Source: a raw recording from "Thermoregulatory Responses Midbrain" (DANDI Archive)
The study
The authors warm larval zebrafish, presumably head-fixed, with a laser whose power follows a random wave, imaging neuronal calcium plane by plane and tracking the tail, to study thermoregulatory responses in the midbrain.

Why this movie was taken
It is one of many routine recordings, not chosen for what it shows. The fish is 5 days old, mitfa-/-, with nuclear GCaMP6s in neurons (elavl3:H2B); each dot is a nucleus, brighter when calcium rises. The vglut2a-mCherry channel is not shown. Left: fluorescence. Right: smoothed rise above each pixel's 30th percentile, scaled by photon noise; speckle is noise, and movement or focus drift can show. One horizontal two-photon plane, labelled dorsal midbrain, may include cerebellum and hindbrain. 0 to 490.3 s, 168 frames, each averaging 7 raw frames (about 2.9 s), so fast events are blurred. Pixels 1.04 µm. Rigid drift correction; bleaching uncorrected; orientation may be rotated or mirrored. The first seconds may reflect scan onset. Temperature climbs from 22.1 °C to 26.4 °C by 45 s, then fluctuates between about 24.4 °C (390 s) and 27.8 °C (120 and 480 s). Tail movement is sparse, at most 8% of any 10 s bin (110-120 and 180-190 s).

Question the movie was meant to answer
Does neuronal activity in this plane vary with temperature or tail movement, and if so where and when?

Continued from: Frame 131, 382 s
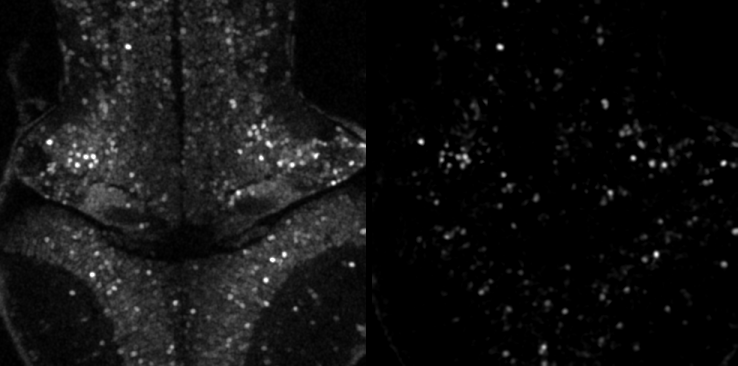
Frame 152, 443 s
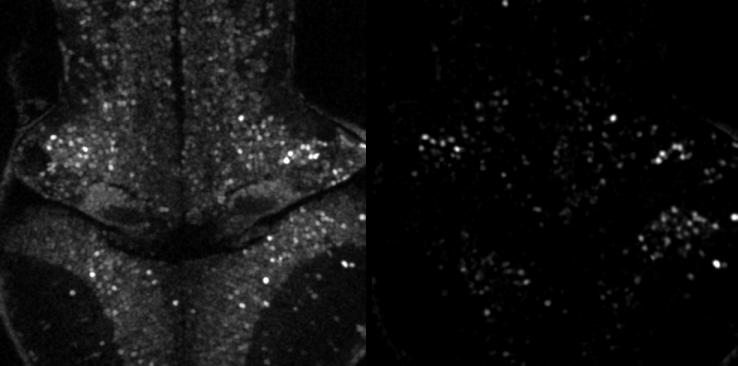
Outer cerebellar cells in both wings answer the rewarming, and tectal assemblies fire with no movement recorded. At 390-393 s, at the 24.4 °C trough, a group near the tectal midline and looser groups on both sides are raised while the wings are quiet. By 396-399 s, as temperature starts up, tight clusters in both wings brighten strongly, more so opposite the short row; they fade by 408 s when warming stops. They stay low while the water cools to 435 s and fire again in both wings at 443 s as it rises from 25.5 to 26.2 °C. Repeated so far from any swim, this strongly supports a response to rising temperature, probably in granule cells.

Tectal neurons switch on at 437 s, before that rise. A patch on the row's side appears beside the neuropil together with a smaller lateral one opposite. By 443 s the row-side patch is looser while the opposite group, about two dozen cells, is clear. Nuclei stay distinct, so spontaneous or visually triggered assemblies are likely. A bright cell within the opposite neuropil joins, possibly an interneuron sharing input.

The medial anterior hindbrain column opposite the row is raised at 417-420 s without its lateral companion or a burst, then fades. No broad burst appears, which is compatible with cool water favouring quiet, but the quiet continues into rewarming.

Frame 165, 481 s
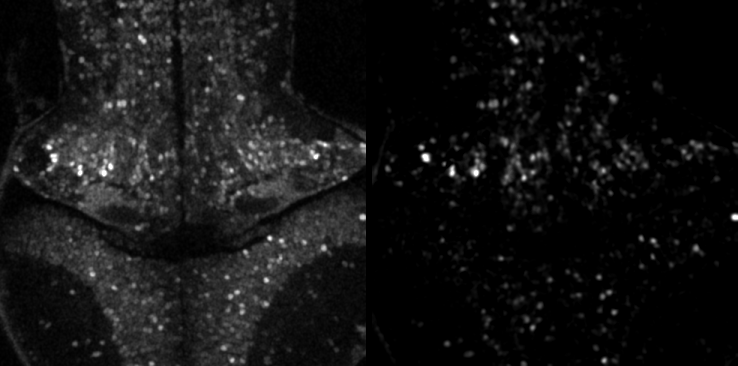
Hindbrain and cerebellar neurons re-enter a broad burst at 481 s, ending the cool-phase quiet as temperature reaches its 27.8 °C peak. The short row and its mirrored partner, already rising at 479 s, join widespread recruitment, with one tailward hindbrain cell brightest. Tail movement returns (5% of the time from 480 s) after two minutes of none, so movement probably inflates the rise. The 117 s burst also came near a heat peak, so warmth may raise swim probability, but bursts at other temperatures show a peak is not required.

The anterior hindbrain bias is unstable beforehand. Medial cells on the row's side are raised at 449-455 s and 467-470 s, but by 479 s the column opposite is clearly the stronger. At 481 s both sides are active, with the row's side ahead, so the burst seems to come with a switch.

Outer cells in both wings brighten strongly at 476-479 s, during the steepest late warming (25.9 to 27.8 °C in 10 s), and dim by 481 s while the water is at its hottest. Again they follow warming, not its level or the swim. The tectal assembly seen at 443 s is gone by 446-449 s. A smaller medial patch in the same tectum appears by 473-476 s, probably a different assembly.

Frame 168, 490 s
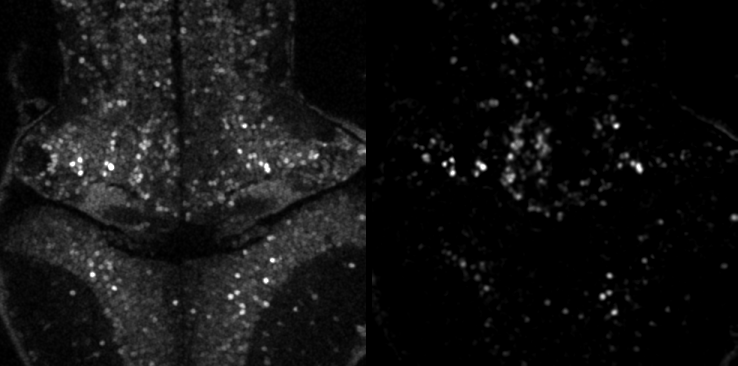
The broad hindbrain burst peaks at 484 s and then collapses, uncovering the anterior hindbrain bias on the short row's side. The row's mirrored partner is nearly lost by 490 s and the row itself is dim, while one column beside the midline and one farther lateral sharpen by 484 s and outlast them, with no matching pair opposite. The opposite column led at 479 s, so this burst, like the one at 53 s, came with a switch of side, whereas at 352-358 s the side was kept.

Across the midline, a sparse arc along the cerebellar rim appears by 487 s. This revives the opposite-side pairing I had doubted, as an occasional link rather than a rule. A few lateral cerebellar cells near the band stay bright, but the outer cells that fired during the warming are low, as expected with temperature now falling.

Over the recording, broad hindbrain bursts accompany every period with clear tail movement. The other clear relation is thermal: a few outer cerebellar cells in both wings brighten whenever temperature rises quickly. Coding of temperature level is harder to separate, because the fish also swims more when warm.

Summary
Hindbrain, cerebellar and tectal neurons run several partly independent activities. A short hindbrain row and its mirrored partner join broad bursts at about 38, 53 (weak), 69, 97, 117, 188, 276, 308, 352 and 484 s. Every 10 s period with at least 4% tail movement contains one, so these cells probably carry a swim-related signal.

Anterior hindbrain columns, one medial and one lateral on each side, hold calcium on one side for many seconds and oppose each other across the midline. They outlast bursts and switch several times, for example at 44-53 s, by 329-341 s and at 479-484 s. In other larvae a probably mutually inhibiting circuit with this layout biases turning (PMC4841782); this is probably the same circuit, but turn direction was not given.

Small groups of outer cerebellar cells in both wings, probably granule cells, brighten when temperature rises: at about 21, 82, 115, 244, 258, 311, 344, 399, 443 and 476 s. Neighbouring cells follow other drives. Compact tectal assemblies fire at 132, 305, 349, 358 and 437-443 s, probably spontaneously or visually driven. Early activity may reflect scan onset.

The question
Activity varies with both tail movement and temperature, in different places. Movement: the row and widespread hindbrain-cerebellar neurons rise in all ten periods of clear tail movement. Smeared nuclei at 117 and 352 s mean movement inflates some gains.

Temperature: a few outer cells in both cerebellar wings follow its rate of rise, about 3 s behind. They dim while the water is still hot, stay silent during cooling, and fire at 82, 399 and 443 s without a broad burst. Cells chosen in one half of the recording predict the other half (correlation 0.6-0.7), and none match the temperature traces given to two other fish. A similar number of hindbrain and tectal cells lean weakly toward cooling, and one cell at a wing tip is active mainly in cool water.

Level coding is unresolved. Many hindbrain cells correlate with warmth, but the fish also moves more when warm (2.0% against 0.6% of the time in the warmer and cooler halves), and what remains after removing bursts is no greater than slow drift could give. In this fish, warmth goes with more swimming; none is recorded from 360 to 480 s.

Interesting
1. Warming cells sit beside cells that ignore warming, in both wings. Rising temperature may reach the cerebellum as a signal separate from swimming. Fairly sure of the response, unsure of cell type. Test: repeated heat steps, a granule-cell label and the vglut2a channel.

2. Side bias and swim drive are separable. The columns keep their side through the 188, 308 and 352 s bursts, switch with those at 53 and 484 s, and can switch (329-341 s) or go quiet (382 s) without one. Moderately sure. Test: compare column side with tail-bend direction, and silence one side.

3. The short row begins rising at 264-270 s, while the tail is still, ahead of the 276 s burst, and climbs slowly before 188 s, but barely leads at 352 s. It may carry preparatory drive. Unsure of identity. Test: faster cytoplasmic imaging, spinal backfills and single-cell ablation.

4. A tectal assembly on the row's side precedes two bursts by about 3 s (305-308 and 349-352 s), though not after 132 s. It may help trigger swimming. Low to moderate confidence. Test: repeat in darkness, with optogenetic activation of one assembly.

